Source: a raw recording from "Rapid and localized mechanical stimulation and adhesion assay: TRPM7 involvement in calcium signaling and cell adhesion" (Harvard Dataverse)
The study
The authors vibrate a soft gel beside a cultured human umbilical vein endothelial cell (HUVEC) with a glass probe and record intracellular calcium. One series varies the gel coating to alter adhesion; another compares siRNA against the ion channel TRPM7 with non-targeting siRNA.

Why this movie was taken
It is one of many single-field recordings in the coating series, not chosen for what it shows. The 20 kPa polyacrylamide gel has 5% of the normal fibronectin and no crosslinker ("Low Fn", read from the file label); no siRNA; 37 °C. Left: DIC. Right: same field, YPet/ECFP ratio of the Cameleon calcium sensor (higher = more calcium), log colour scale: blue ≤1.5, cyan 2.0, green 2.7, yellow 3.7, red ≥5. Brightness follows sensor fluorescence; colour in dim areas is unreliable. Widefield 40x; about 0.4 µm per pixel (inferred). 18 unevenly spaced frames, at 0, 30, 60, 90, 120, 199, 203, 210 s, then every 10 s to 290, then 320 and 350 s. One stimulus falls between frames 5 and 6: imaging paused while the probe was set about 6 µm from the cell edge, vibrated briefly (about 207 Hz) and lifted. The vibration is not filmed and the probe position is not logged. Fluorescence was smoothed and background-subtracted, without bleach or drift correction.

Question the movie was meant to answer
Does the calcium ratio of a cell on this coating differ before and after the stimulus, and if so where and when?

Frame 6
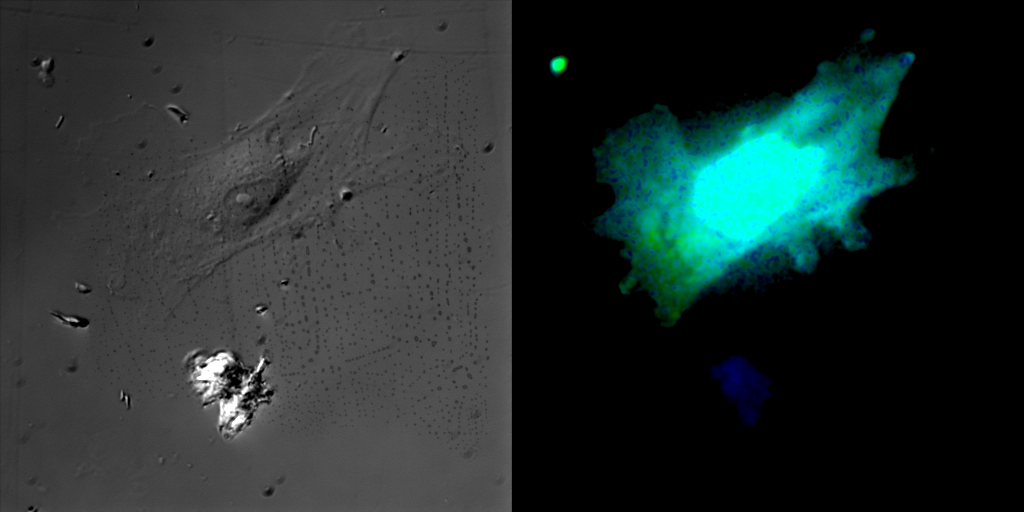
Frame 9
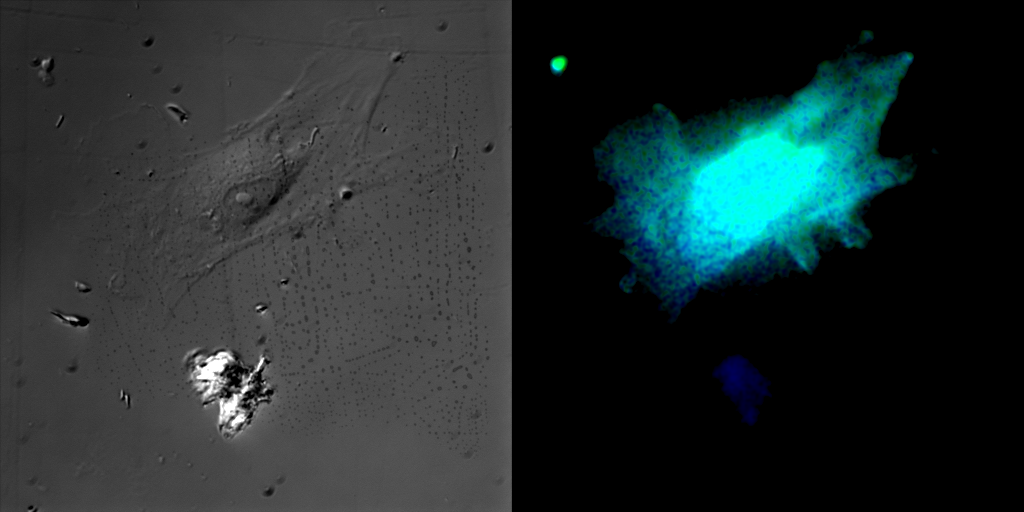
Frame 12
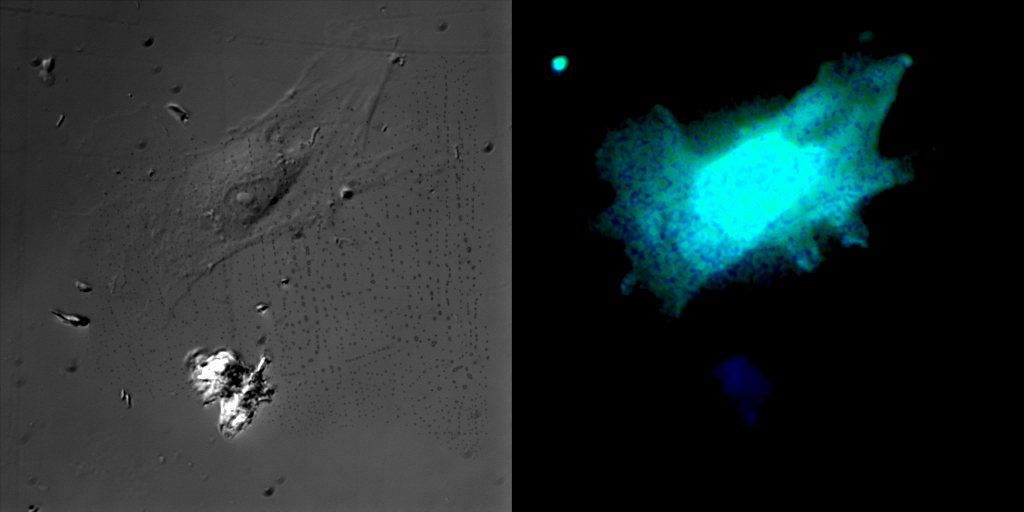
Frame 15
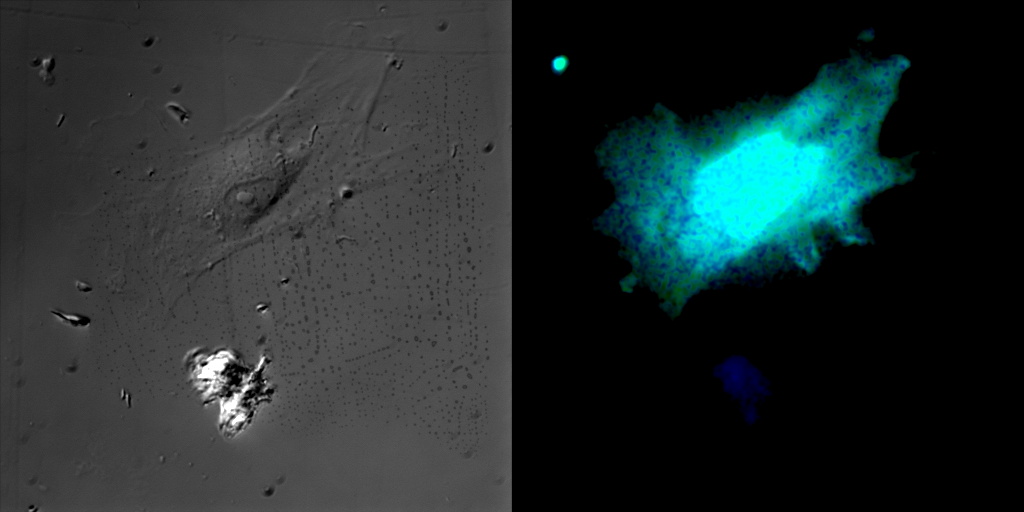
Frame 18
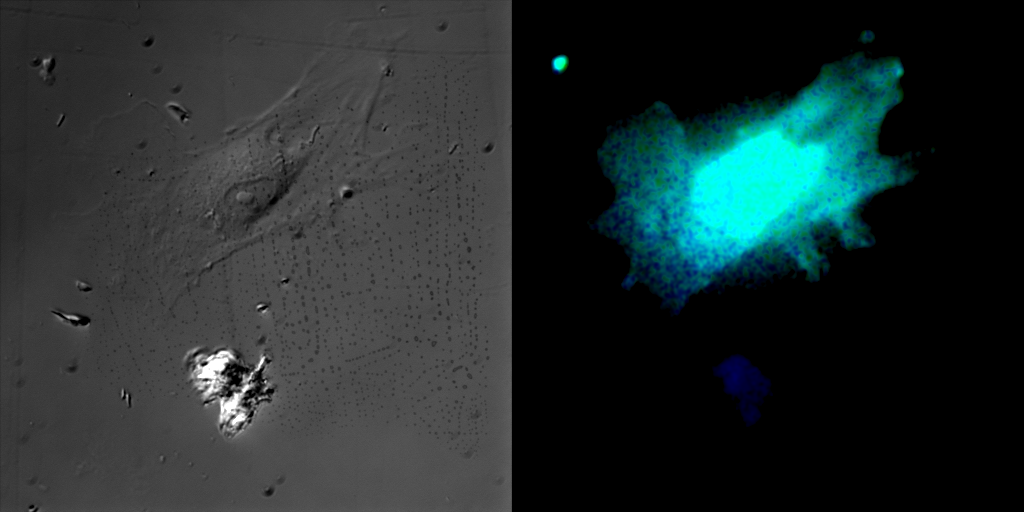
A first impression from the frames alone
Roughly 40 s spacing of three confined calcium rises, possibly a local rhythm started by the stimulus. Frames: the corner is raised at 199 s, again at 240-250 s and again at 280-290 s, with returns to its resting ratio of about 1.8 in between. First-seen times are about 40 s apart. If a strict 40 s rhythm with rises of 10 s or more had already been running, the pre-stimulus frames at 0, 30, 60, 90 and 120 s would have sampled it at four phases 10 s apart and should have caught at least one rise. All five are at rest. Inference: a regular pre-existing oscillator is therefore unlikely, although irregular earlier flickers are not excluded. A subcellular oscillator in thin lamella, through ER release and refilling or tension-gated entry that resets, would differ from one passive response. Limits: three events, the true first onset lies in the 79 s gap, and a fourth rise due near 320 s is not seen.

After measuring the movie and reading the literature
Cell corner flickers with calcium after being shaken
In one of six cells examined, a corner rose in calcium three separate times after the gel beside it was shaken, but three events are too few to call a rhythm, and the opposite end of that cell had already flared once before the shaking.

Three limits come first. Whether the stimulus started these pulses, whether they are rhythmic, and what causes them cannot be tested in this dataset. The pattern was found in 1 of 6 cells.

What is seen is secure. The lower-left corner rests at a ratio of 1.76-1.78 in five frames before the stimulus, stands at 2.37 at 199 s, falls to 1.80 by 220 s, rises to 1.94-1.97 at 240-250 s and to 2.12-2.07 at 280-290 s, and is at rest at 320 and 350 s. Dim tiles elsewhere vary by 0.034, never above 0.12. The rise fades away from the tip. The movie is single-plane, without projection or time averaging; smoothing over 1.5 px cannot make a 40-px patch, and a per-frame background error should shift other dim rims, which stayed flat. Uneven, 10 s sampling can, however, make spacing look more regular than it is.

The rhythm is undecided. First onset is unseen, so the intervals are about 31-120 s and 30-50 s. Periods of 40.5-48.5 s fit all frames from 220 s on and would have shown before the stimulus, so a steady pre-existing clock is excluded in that model. But irregular pulses would escape the five early frames 16-30% of the time, and near-equal intervals arise by chance in 16-44% of irregular series.

Evidence against a stimulus-started oscillator: 0 of 5 other movies show repeated rises from rest. Two of five show a late rise at the stimulated pole on an unrecovered plateau. This cell's opposite process rose to 2.88 before any stimulus. Evidence against the spontaneous reading: 28 pre-stimulus frames in the other five movies hold no comparable event. Retraction does not explain the timing: the tip moved in from 199 to 260 s but showed no net movement through the larger rise at 280 s.

I favour the ordinary response followed by two further local pulses, no clock required (about 55%); spontaneous pulses about 25%; a stimulus-started oscillator about 13%. Mechanism is untested. Earlier work by the group shows that the vibration response in HUVECs needs external calcium, and becomes mainly local when ER stores or PLC are inhibited.

The source paper measures only the maximum near the probe and says no flickers were noticed. Confined, repeated edge pulses are known in migrating cells and as Piezo1 flickers; force-induced oscillations were found in mesenchymal stem cells but not bovine aortic endothelial cells. What is left as new is one HUVEC corner that pulsed twice more after its response. Imaging at 1 Hz before and after, with a sham probe, would decide.

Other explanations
1. Spontaneous pulses unrelated to the stimulus (about 25%). For: the opposite process rose to 2.88 at 120 s, before the stimulus; silence in five sparse frames is weak evidence. Against: that is 1 event in this cell, at another place; in the other 5 movies 28 pre-stimulus frames show no comparable event (only single-tile blips in the uncoated movie); the first rise has the size, place and timing of a response.
2. Stimulus-started local oscillator, about 40-48 s (about 13%). For: fits the frames from 220 s and the silent pre frames. Against: three events, first interval unknown, non-monotonic amplitude, 0 of 5 other movies.
3. Pulses driven by retraction of the corner: disfavoured as a separate cause. The tip moved in about 12 px between 199 and 260 s, but not at all net between 260 and 350 s, when the larger later rise occurred; step versus ratio rho = 0.33, p = 0.29 and -0.08, p = 0.82.
4. Drift, focus, background or dim-pixel hue (about 5%): equally dim rims flat, threshold-independent, DIC shift at most about 3 px, sharpness steady. pH or another non-calcium sensor change is not testable.
5. Strict 40 s oscillator already running (about 2%): excluded by sampling in the model of; a 30 s period would alias with the pre frames but does not fit the later ones.

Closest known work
Nearest for this system: PMC3203865 (opened, passages): same group, HUVEC and Cameleon with gel vibration; responses classed global/local/none, with EGTA, Gd3+, thapsigargin and U73122 effects; nothing on repeats at one site in the passages read.
Nearest for the phenomenon: PMC4421034 (opened, passages; review): pulsatile local Ca2+ at the front of migrating cells, synchronised with lamellipodial retraction (citing Tsai & Meyer 2012, not read). Same: repeated confined edge pulses. Differs: migrating cells, no probe.
PMC4422584 (opened): same experiment, local transient, no flickers noticed.
PMC6685976 (opened, passages): traction-evoked Piezo1 flickers, commoner at the periphery, without external force.
PMC4337650 (opened, passages): laser-tweezer pulling induced Ca2+ oscillations, without external calcium, in human mesenchymal stem cells but not in bovine aortic endothelial cells.
PMC5702060 (abstract only): puffs recur at fixed sites in HEK cells.
Left as new: only that, in one HUVEC, confined rises of about 10-30 s recurred twice at one corner after a local vibration.

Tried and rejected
Drift, focus, brightness threshold, tip-following ROI and dim-rim controls do not explain the rises. Missing rise at 320 s as evidence against a rhythm: rejected, since fitting periods predict rest at 320 and 350 s. Retraction coupling: tested, not found. My own earlier count of a weak repeat in Low-Fn 04-27 C5 is withdrawn: it fails the common detector. The common detector fires on scattered tiles elsewhere (1-4 tiles, mostly 0.12-0.16, in clean movies), so isolated small hits were not counted; it is also biased upward by a running minimum. Late rises in the uncoated movie: set aside, a second object moves through the field.

